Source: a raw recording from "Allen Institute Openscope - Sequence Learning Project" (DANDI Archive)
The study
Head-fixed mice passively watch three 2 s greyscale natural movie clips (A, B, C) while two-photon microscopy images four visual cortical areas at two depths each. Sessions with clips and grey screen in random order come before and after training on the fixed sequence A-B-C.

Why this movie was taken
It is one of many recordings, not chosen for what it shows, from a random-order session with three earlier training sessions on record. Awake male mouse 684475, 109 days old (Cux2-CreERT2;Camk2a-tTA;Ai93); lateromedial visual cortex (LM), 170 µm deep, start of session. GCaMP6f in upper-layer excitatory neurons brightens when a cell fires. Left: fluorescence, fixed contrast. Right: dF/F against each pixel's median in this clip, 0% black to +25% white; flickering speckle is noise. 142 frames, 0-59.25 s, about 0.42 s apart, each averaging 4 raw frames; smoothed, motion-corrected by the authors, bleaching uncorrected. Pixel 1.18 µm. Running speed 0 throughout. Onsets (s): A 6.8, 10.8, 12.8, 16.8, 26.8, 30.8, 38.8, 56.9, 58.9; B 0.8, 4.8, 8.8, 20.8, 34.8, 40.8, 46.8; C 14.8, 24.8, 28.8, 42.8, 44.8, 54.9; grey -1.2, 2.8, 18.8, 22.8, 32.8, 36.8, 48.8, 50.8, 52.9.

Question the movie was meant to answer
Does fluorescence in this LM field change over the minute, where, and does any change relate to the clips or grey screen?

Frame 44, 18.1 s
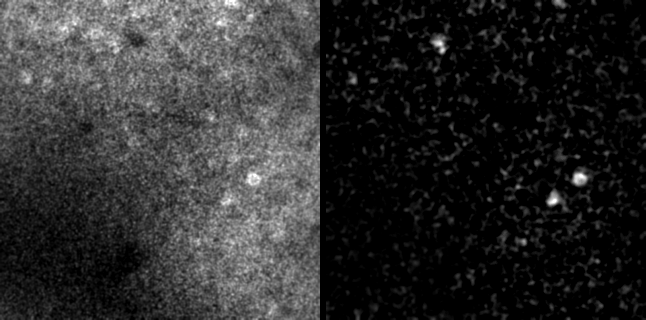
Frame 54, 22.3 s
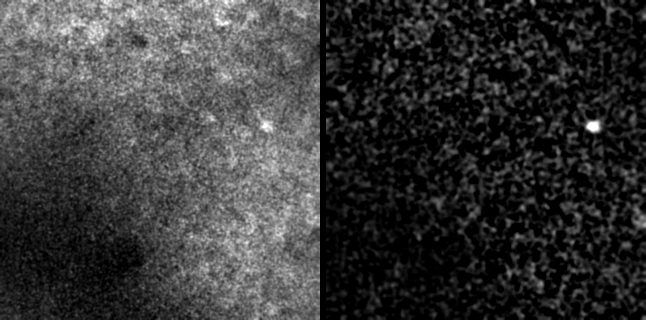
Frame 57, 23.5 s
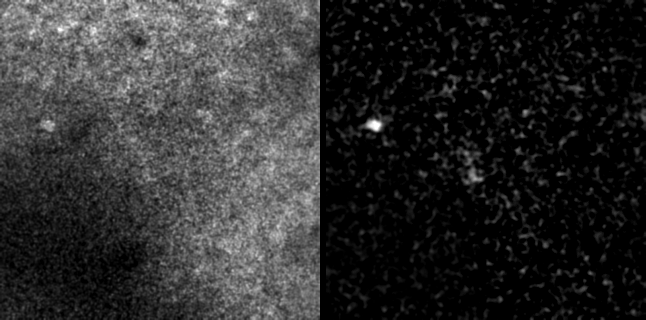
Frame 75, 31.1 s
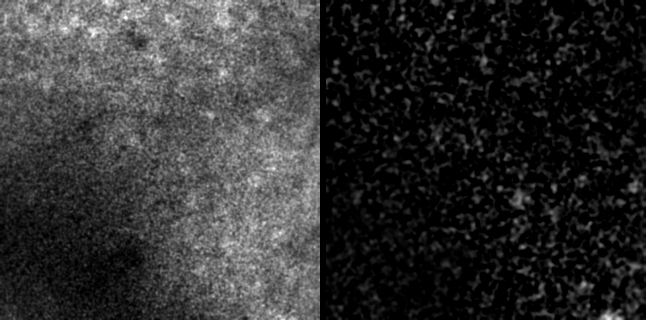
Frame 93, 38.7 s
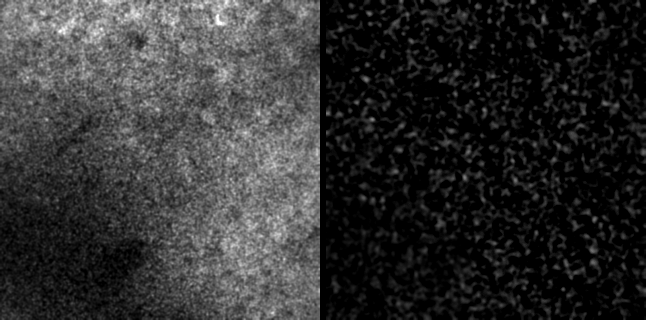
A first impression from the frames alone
Early-B site fires in grey after A, where training would predict B: a possible omission response. Seen: this site fires early in six of seven Bs and in three grey periods, 0.5-0.9 s in (19.3-19.7, 23.5 and, weakly, 33.6 s). Set against the onset list, both grey periods that directly follow A (18.8 and 32.8 s) contain a flash, but only one of four that directly follow B (22.8 s; not 2.8, 36.8 or 48.8 s). Later unbroken grey contains none. The site stays dark when A is followed by A or C. Background: this mouse has earlier sessions of training on A-B-C, so A predicts B. Established: sequence training can produce responses to omitted, expected elements in mouse visual cortex. Inference: the site may signal expected B when nothing replaces it, and a real A or C may override that signal. The counts are tiny, the 33.6 s flash is weak, and the strongest grey flash follows B, so spontaneous firing or a clip-offset response remains possible. The notes called this grey firing occasional and did not sort it by the preceding clip.

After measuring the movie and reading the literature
Clip-B cell also fires when grey replaces clips
One mouse visual-cortex cell that fires at the start of film clip B also fired at 6 of 12 switches from a clip to a grey screen, after clips A, B and C alike, so a response to the switch fits better than a signal that an expected B was missing, although only one such cell was counted and no recording from before training was available.

The omission reading needs three tests that cannot be run here: a pre-training session, a whole-session shuffle, and more A-to-grey trials (two exist for this cell). What follows concerns one cell.

The firing is real. With gamma undone and the surround subtracted, the cell fires to 6 of 7 Bs (z 5.5-8.2) and in grey at 18.8 s (z 8.5), 22.8 s (z 11.6) and, weakly, 32.8 s (z 4.6), with no response to A, C or continued grey. The field does not drift and the spot is cell-sized. Averaging four raw frames cannot create it but blurs its timing. Yet 2/2 after A against 1/4 after B gives p = 0.20, or 0.07 by circular shift.

The most useful test came from the same mouse one day earlier. The field is displaced by 17 px and the cell is recognisable beside the same vessel. It fires at grey onset after B (6.8 and 26.8 s) and after C (10.8 s, z about 12). Pooled, grey hits follow A 2/2, B 3/9 and C 1/1, and grey after grey gives 0/6. After B and C the trained successor is not B, so a missing B cannot explain those four. A general missing-stimulus signal still could.

Grey responses come later than B responses (centroid 0.69-0.93 versus 0.41-0.62 s, p = 0.0004), after all three predecessors; half-rise times overlap (p = 0.026). My inference is separate triggers: the opening of B, and the switch to grey. Which image feature drives either is untested.

Some results go the other way. Only 6 of 12 clip-to-grey switches work, and that count against 0/6 has p = 0.054. The rate after A is high. Both kinds of response stop late in both random movies. In the training movie the cell is already raised in the last frame before B in the final six of ten repeats, ahead of a neighbouring B cell, and not before A or C (p = 0.001). That hints at anticipation, but most of those frames overlap B onset, it was found after the fact, and a shorter latency that day would look the same.

Two other mice show no excess of active sites in grey after A; one contains a site firing at grey after A, B and C.

No paper for the dataset was found. The nearest opened paper concludes that visual-cortex omission responses are best explained by OFF responses and possibly temporal expectation (PMC12094227); sequence training with a baseline did raise omission activity in V1 (PMC10849505). What is left as new is one LM cell with both responses, seen across three recordings.

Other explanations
1. Missing-B signal after A (first reader), about 7%. For: A>grey 2/2; circular-shift p = 0.07; in the training movie the last frame before B is raised (mean z 2.4, six of ten at z ≥ 1.5, all from 26.8 s on) against frames before C and A (p = 0.001) and against A endings in the random movies (p = 0.013), and the cell leads a neighbouring B cell in those six repeats. Against: grey firing after B (3/9) and C (1/1); grey firing later than B firing; in the random movies the frame before B after A is z -0.1, 0.8, 0.5, 2.4; 2/2 versus 4/10 pooled, one-sided p = 0.23. The lead is weak evidence: frames last 0.42 s and most of those six overlap B onset, so only one (-0.33 s, z 4.0) is hard to ascribe to B, and the frame-time convention is not known. The 'A or C overrides' clause is unnecessary, because A and C drive no response after any predecessor.
2. General omission signal (anything expected is missing), about 8%. Fits all three predecessors and cannot be separated here from an offset response.
3. Spontaneous firing falling in grey by chance, about 8%. For: 50% reliability, clustering in time. Against: no event in A or C trials of the random movies, 0/6 in grey after grey, recurrence in a second session.
4. Imaging artefact, under 2%. Against: stable field, ring-subtracted z up to 12, same cell in three recordings.

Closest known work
PMC12094227 (opened at passages): nearest. Mice, visual cortex, omitted images. Same: firing after an image gives way to a blank; the authors conclude that within that task omission responses are best explained by OFF responses and possibly temporal expectation, describe a cluster with a transient onset response and in some instances a smaller offset one, and found no neuron specific to omission of its preferred image. Differs: active task, flashed images, spikes.

PMC10849505 (opened at passages): layer 2/3 two-photon in V1 after ABCD training; raised activity when an expected element is omitted, which is the first reader's idea. Differs: V1 gratings, 250 ms elements, omission by holding the previous image, pre-training baseline.

PMC8397750 (opened at passages): repeated natural movie in V1, sparse episodes stable in time with unstable gain. Same: B response recurs at a similar time across sessions with variable strength. Differs: no offset or predecessor test in the passages read.

PMC11787536 (abstract in search only): omissions, VIP and excitatory cells. Not opened.

Left as new: only one LM cell with both a clip-B onset and a grey-onset response, followed across three recordings.

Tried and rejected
- A>grey excess: within movie one-sided p = 0.20; pooled 0.23; active period only 2/2 versus 4/7, two-sided 0.5; circular shift 0.07.
- Threshold: z > 3 or 4 gives A 2/2, B 3/9, C 1/1; z > 5 or 6 gives 1/2, 2/9, 1/1.
- ROI radius 4, 6, 8 px: same B and grey pattern; the 32.8 s event falls to z 3.7 at 4 px.
- B after A or grey 8/9 versus after C or B 1/6 (p = 0.011, post hoc): not kept as a claim, because it is confounded with the late silent period; a neighbour does fire on C-to-B trials.
- Field-wide A-to-grey excess: main 0.012 versus 0.006 after B; other2 0.010 versus 0.023 after B; other3 0.002 versus 0.009 after C, as fractions of site-trials. No consistent excess; the automatic site list includes noise sites.
- rec_16015142 not opened: no grey, another mouse.

